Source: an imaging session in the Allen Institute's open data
# Both ends of a layer 5 neuron: what reaches the apical tuft in a mouse that hardly stopped running

A layer 5 pyramidal neuron lives at two depths. Its cell body sits deep in the cortex and sends the output. Its apical dendrite climbs to the surface and spreads into a tuft in layer 1, where axons from other cortical areas and from the thalamus arrive. In this recording from the primary visual cortex of one mouse, eight neurons could be followed at both ends for 76 minutes.

The two ends kept an unequal relationship. Tufts virtually never fired without a cell body, yet about two thirds of the events in the cell bodies left no detectable trace in the tuft. In most cells the size of the event largely decided which ones got through. In one cell size counted for less: similar events at the cell body came with either a large, widespread tuft signal or nothing.

The mouse was remarkable too. It ran about 1.7 km, and later in the session broke its run into repeated sprints. This revealed neurons that fire as a sprint begins and neurons that a sprint silences.

## The cells and the experiment

The mouse was a female of five and a half months carrying the calcium indicator GCaMP6f in Rbp4-Cre neurons. This line is known to label layer 5 pyramidal cells, both those projecting within the cortex and striatum and those projecting to the thalamus and brainstem. The two classes cannot be told apart here.

A two-photon microscope sampled eight planes, each 400 µm across, about 9.5 times a second. Four lay in layer 1, 20 to 35 µm deep. Four lay a nominal 280 to 370 µm deep, among the cell bodies and the bases of their apical trunks. That is shallow for layer 5, so the cells' identity rests mainly on the mouse line. Many neurons appeared in more than one deep plane. Counted once each, the 127 clearly active deep profiles came to about 83 cells. The focus sank slowly through the session, enough to double one cell's signal in one plane and halve it in the next.

There was no task. The head-fixed mouse, free to run on a disc, watched 55 short films once each. Midway, one 81-second film played 20 times in a row. The films themselves were not available, so what they showed is unknown.

An "event" below is an abrupt rise in calcium well clear of the noise, probably a burst of spikes. Single spikes would mostly be missed. The median cell produced 1.5 events a minute, and about 3% of cells had one in a given second.

## Tufts do not fire alone

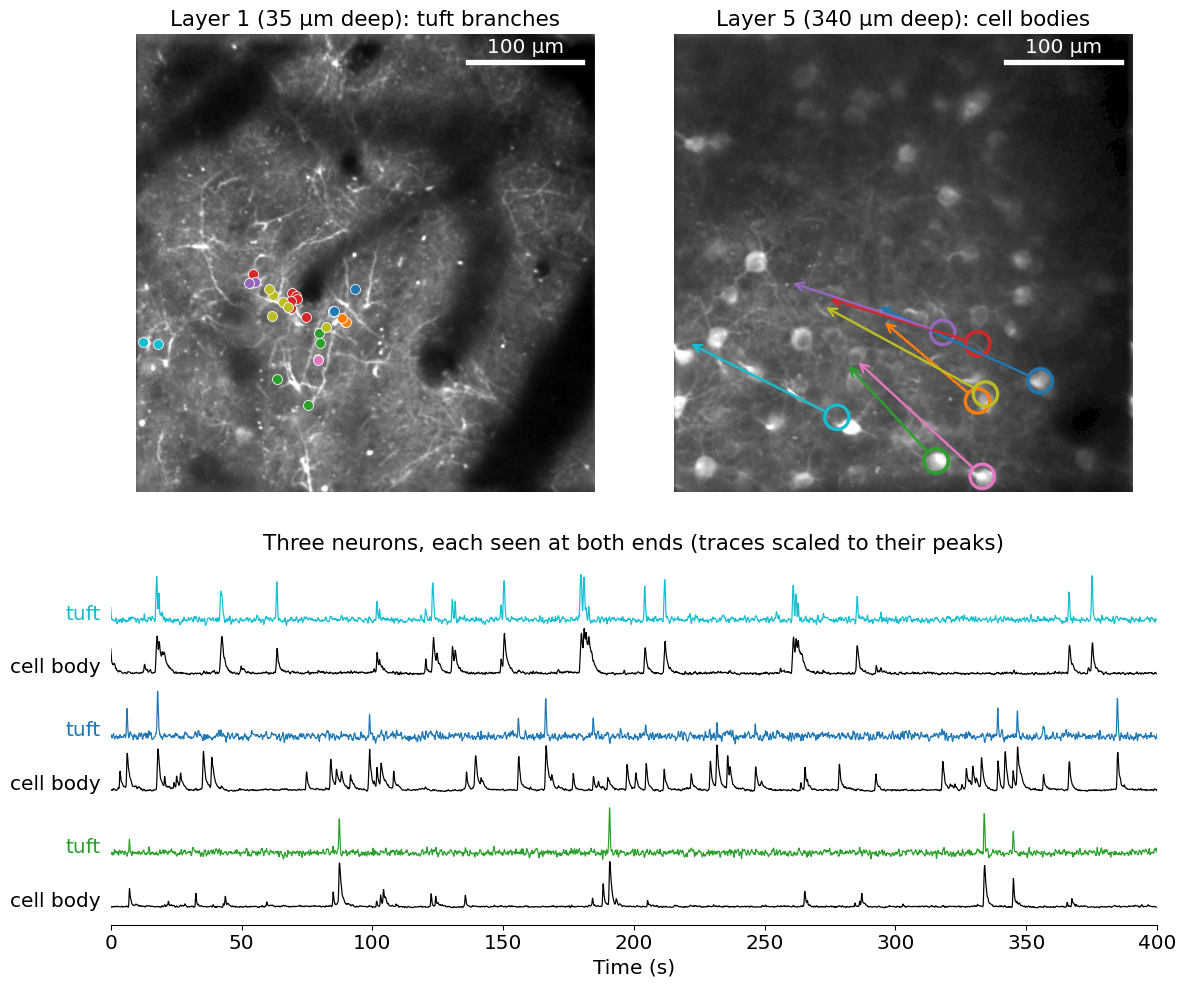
*Dots mark patches of tuft from all four shallow planes. Rings of the same colour mark their parent cells, from several deep planes. Arrows run from each cell body to the position of its tuft.*

Thirty of the 91 patches outlined in layer 1 clearly shared their activity with a particular deep neuron, and they belonged to eight neurons in all. Nearly all the other patches were too faint to pair.

The pairing rests on activity, but geometry supports it. Each neuron's patches were centred 108 to 161 µm to one side of its cell body, and all eight were displaced in the same direction to within a 30-degree spread. That is what parallel dendrites would do if they crossed the imaging planes at a slant of about 23 degrees. Light leaking between planes would give no displacement.

A shared response to the films does not explain the pairs either. They were identified during the films shown once. During the repeated film, with the average visual response removed, tuft and parent still fluctuated together, with a median correlation of 0.44 against about 0.01 for other cells. Seven tufts again matched their own parent best. The eighth was mixed with the branches of a neighbour.

Of 554 large tuft events, 487 (88%) coincided with an event in the parent cell body. All the other 67 coincided with an event in one of a few neighbouring cells, which chance would give about a quarter of the time. They were therefore probably signals from intermingled branches. Single patches told the same story: 998 of their 1,000 large events coincided with activity in one of the eight cell bodies, against 30% by chance. Even in the unpaired patches, three quarters of the rare large events did so.

Tuft events were brief, lasting about 0.44 s at half height against 0.73 s in the cell body, as expected if thin branches clear calcium faster. The two rose within one imaging frame of each other, so which end led is unknown. Small signals confined to a spine or a twig would have been invisible. Large dendritic events, though, were events of the whole neuron.

## The tuft follows mainly the strongest output

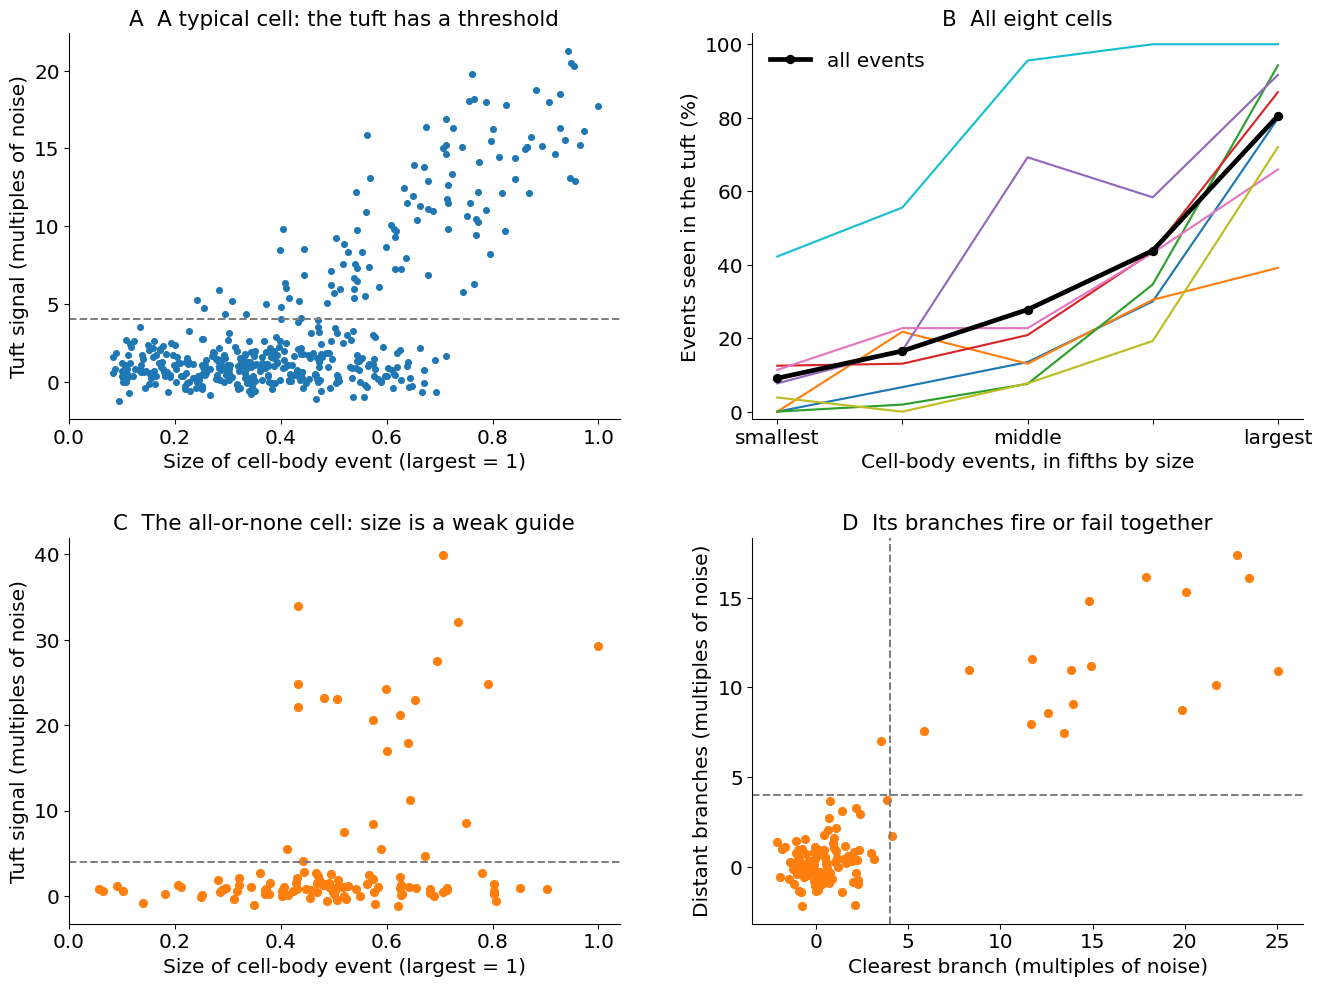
*A: every event of the most active paired cell. B: each coloured line is one neuron. C and D: every event of the cell drawn in orange. Dashed lines are the criterion for a tuft signal. Event sizes allow for the drift in focus.*

In the other direction the coupling was weak. Of 1,686 events in the eight cell bodies, 35% appeared in the tuft, where chance would give 3%. Looser or stricter criteria gave 30 to 39%. Six of the cells passed about a fifth to a third of their events, one about half and one about three quarters.

Size mattered most. From the smallest fifth of each cell's events to the largest, the share seen in the tuft rose through 9, 17, 28, 44 and 81%. A faint but proportional copy hidden in noise would not fully explain this. In the median cell, events two thirds the size of the largest class produced an average tuft signal only about 30% as large. The typical tuft behaved as though it had a threshold, although the indicator's own nonlinearity may sharpen that impression. The two best-coupled tufts instead followed their cell bodies roughly in proportion.

Other work supplies a likely mechanism. In slices of mouse visual cortex, spikes travelling back from the cell body ignite a dendritic calcium spike once they exceed a critical frequency of about 90 Hz (Shai and colleagues, 2015, PLoS Computational Biology). In awake mice, Francioni and colleagues (2019, eLife) found the same asymmetry as here, with about 40% of somatic events fading before the tuft. The loss here is larger, 65%, but these branches were dim, so the difference need not be biological.

Context added little. Events at a cell's favoured moments in the film reached the tuft no more often than other events of the same size. During running above 50 cm/s, 42% of events reached the tuft, against 29% below 30 cm/s. For the same cell and similar event size, that gap shrank to about 4 percentage points. Francioni and colleagues found no effect of running on coupling. Any effect here was small.

## One tuft is nearly all or none

One neuron followed the size rule only loosely. Of its 115 events, 91 left the tuft silent and 16 drove it to more than 15 times the noise, with only eight in between. Its smallest events never got through, but even among the largest fifth only about 40% did, against 66 to 100% in the other cells.

Among the larger half of its events, 12 with a strong tuft signal and about 40 with none differed in average size at the cell body by only 8%. In the tuft, the first group reached about 23 times the noise and the second averaged zero.

The contrast appeared in three separate layer 1 planes, and it was not confined to one branch. Faint branches 120 to 190 µm away, presumably of the same tuft, joined in all 16 strong events and in none of the failures. Strong events were commonest early, making up a third of the cell's events in the first 20 minutes and 7% afterwards. They still occurred in the last minutes, so the tuft had not simply drifted out of view.

Something that the cell body's calcium barely reports therefore helped decide whether this tuft took part. Because distant branches acted together, the likely event is a calcium spike that ignites, or fails to, near the top of the trunk. The deciding factor could be the fine timing of spikes within a burst, excitation arriving in layer 1 at the right moment, or inhibition. Electron microscopy shows that the distal tufts of layer 5 cells receive an unusually high share of inhibitory synapses (Karimi and colleagues, 2020, eLife). An inhibitory gate is thus possible, but it remains a guess about one cell.

## A flat population rate hides different responses to running

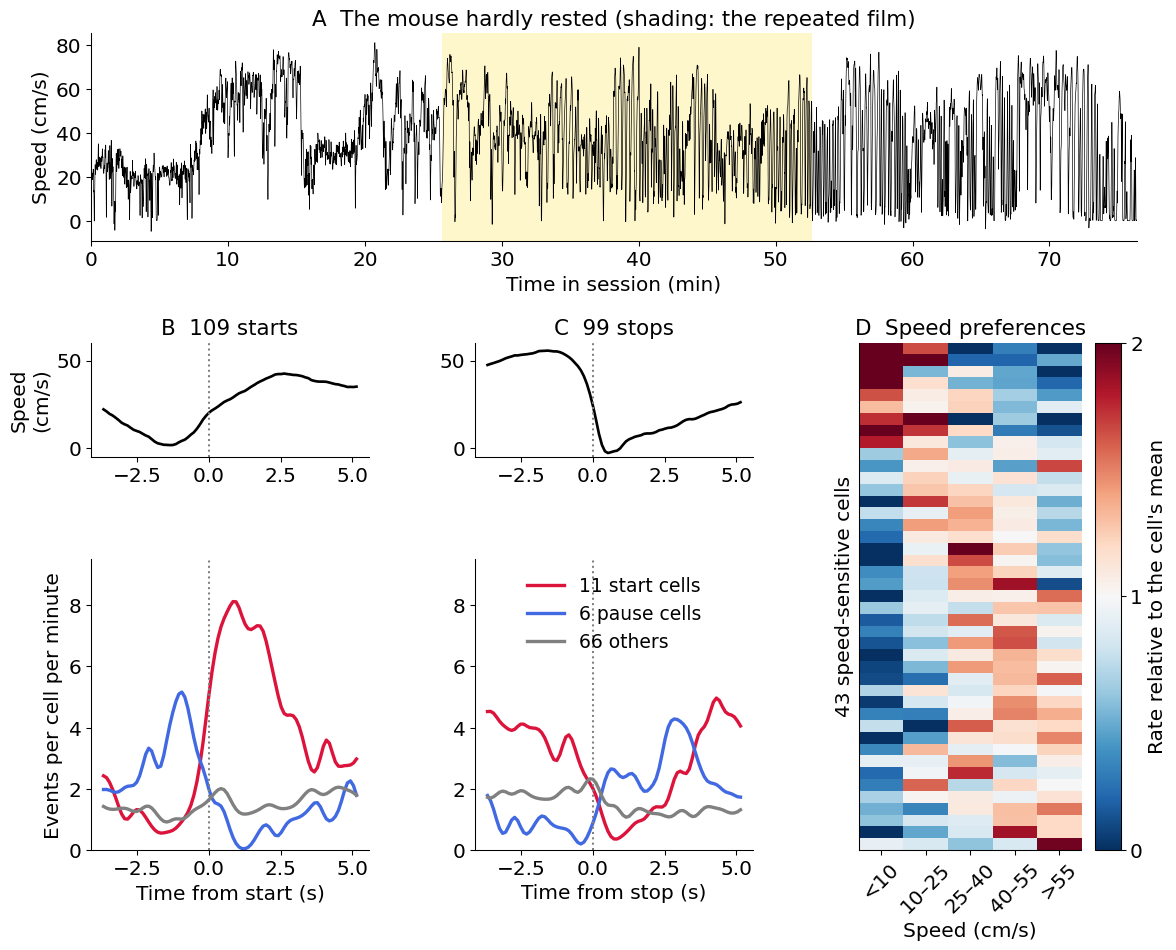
*B and C: time zero is when speed crosses 20 cm/s. D: cells are ordered by their preference in half of the session and displayed using the other half.*

The mouse moved faster than 5 cm/s for 92% of the session, at a median of 37 cm/s. It ran steadily at first. In the last third it repeatedly sprinted and braked, typically stopping every 16 seconds. Its speed did not reliably follow the repeated film, which helps to separate movement from vision.

As a population, the cells cared whether the mouse was moving but hardly how fast. They averaged 1.2 events a minute below 10 cm/s, and 1.6 to 1.9 in every faster range. Complete stillness was rare and came mostly near the end. In the roughly 60 still seconds of the last 11 minutes, the rate fell to 0.5 events a minute, against 1.9 during running in the same period.

Individual cells were more particular. Activity varied with speed in 43 of the 83, beyond slow drift and beyond chance alignments of activity with running. Seven were most active below 10 cm/s, eight above 55 cm/s, and 28 somewhere between. Their speed profiles repeated across interleaved halves of the session, with a median correlation of 0.8.

Much of this reflected stopping and starting rather than a preferred speed. About 60% of these cells were least active below 10 cm/s. Some 25 cells remained sensitive to speed once starts, stops and acceleration were allowed for. During 43 minutes of sustained running, more than three seconds from any stop, only three were clearly sensitive, against about a dozen in equally long samples of running that included the seconds around stops.

Rising, falling and peaked speed tuning are all known in mouse visual cortex (Christensen and Pillow, 2022, Nature Communications). Here the differences between cells nearly cancelled over a wide range of speeds. A single gain signal applied equally to all cells could not do this. The cells probably receive different mixtures of movement-related excitation and inhibition.

## Starting a sprint exchanges one group of cells for another

Across 109 starts, 11 cells increased their activity from 1.0 to 7.4 events a minute, comparing the two seconds before with the two seconds after. The strongest went from 0.5 to 16.5. Six other cells were suppressed, falling from 3.7 to 0.7. Cells picked on half of the starts changed similarly on the other half.

The 99 abrupt stops reversed the exchange. Start cells fell from 3.7 to 0.8 events a minute, and the suppressed group rose from 0.7 to 2.3. These "pause cells" peaked about a second before the next sprint got under way, around the first slow steps, so they do not simply signal rest.

Start cells also carried more than speed. At a similar speed of about 34 cm/s, they produced 7.5 events a minute while the mouse accelerated, 3.0 while it held steady and 2.7 while it slowed. The 66 cells in neither group barely distinguished acceleration from steady running, at 1.6 and 1.5.

Movement of the brain is an unlikely cause. Seven of the 17 cells were visible in a second plane, and all seven changed in the same direction there. A shift of focus would tend to brighten one view and dim the other. The effects were also present without any correction for surrounding tissue, and they survived removal of the average film response.

The source of the signal is open. A copy of a motor command, a surge of arousal, or eye movements accompanying each start could all produce it. No pupil or gaze measurements were available to separate them.

## The film drives sparse responses whose pattern changes with running

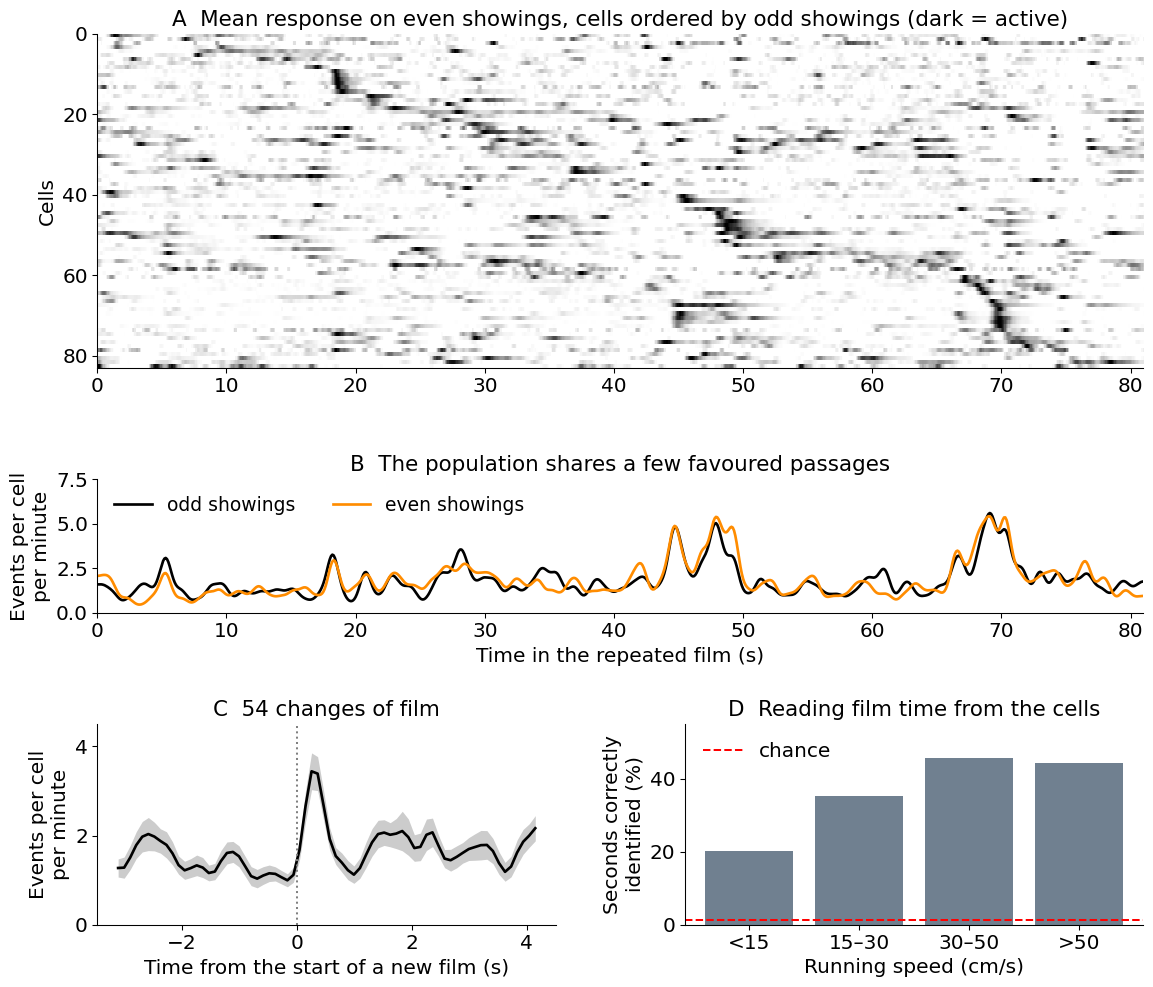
*D: the readout learned from the other showings, during which the mouse was mostly running.*

Vision was nevertheless the stronger influence. During the repeated film, the moment in the film predicted activity better than running did in 67 of the 83 cells. All 83 followed the film more than chance would allow, and 69 still did when only their discrete events counted.

Most were unreliable. The median correlation between two showings was 0.13, and the typical cell produced an event at its best moment on only 30% of showings, or 20% when that moment was chosen from other showings. A minority were dependable: seven responded on at least 80% of showings, and the best cell had a correlation of 0.89.

The cells did not divide the film evenly among themselves. Three passages totalling 13 of the 81 seconds held the peak responses of 39 cells. The population fired 4.1 events per cell per minute in the most effective tenth of the film and 1.2 in the least effective tenth.

Shared preferences carried over to other material. The 34 well-separated pairs that responded most alike to the repeated film were also correlated during the films shown once, at a median of 0.13 against zero for other pairs. Such cells probably share inputs tuned to the same visual features and the same part of the screen.

Together the cells identified which of the 81 seconds was playing on 40% of occasions in a held-out showing, where chance is 1.2%. Accuracy was 45% when the mouse ran faster than 30 cm/s and 20% below 15 cm/s. Only about 6 points of that 25-point gap arose because the mouse slowed during less distinctive scenes.

Much of the gap arose because slow moments had a pattern of their own. For 33 seconds of film seen often enough at both speeds, a readout given just two examples of each scored 26% within fast running and 22% within slow moments, a difference too small to be secure. Learning at one speed and reading at the other gave only 13%.

Better visual coding during running is well established, and Christensen and Pillow attribute it to more reliable single cells. In this mouse, whose slow periods were only brief interruptions, slowing altered the response to a scene more clearly than it degraded it. A rapid change of cortical state could do this, and so could shifts of gaze during braking.

## A new film causes a brief burst, and repetition changes little

At the 54 changes to a new film, the event rate rose from 1.2 to 3.1 per cell per minute between 0.1 and 0.6 s after the cut. It was back near its usual level within a second. The mouse did not speed up at these moments. Even this burst involved only about two of the 83 cells per cut. Its brevity fits a visual transient curtailed by adaptation and inhibition. The end of the last film, a single occasion, produced no obvious response.

Twenty consecutive showings did not tire the population. Its rate stayed between 1.6 and 2.0 events per cell per minute, with no downward trend, and the first showing was not the strongest.

The pattern of activity shifted slightly. Neighbouring showings correlated at 0.22, and showings 20 minutes apart at 0.17. Of 95 recurring responses in 46 cells, seven grew and six shrank after allowing for running, where chance would give about five in all. Over weeks, individual film responses are known to change in strength while keeping their timing (Xia and colleagues, 2021, Nature Communications). The changes here might be an early form of that. However, the focus drifted and the mouse stopped ever more often over the same period, so they are weak evidence of plasticity.

## What this suggests about layer 5

In this one mouse, layer 5 sent out a sparse visual message whose pattern depended on running, and whose active cells changed with the phase of each sprint. Within the eight neurons seen at both ends, only about a third of that output was detectably echoed in the tuft, mostly the strongest events.

If tuft calcium helps to strengthen layer 1 synapses, as is often proposed, those synapses would learn from a selected part of what their neuron does. The all-or-none cell hints that some neurons apply a further condition. Both ideas go beyond this recording, which involved no task and measured no synapses.

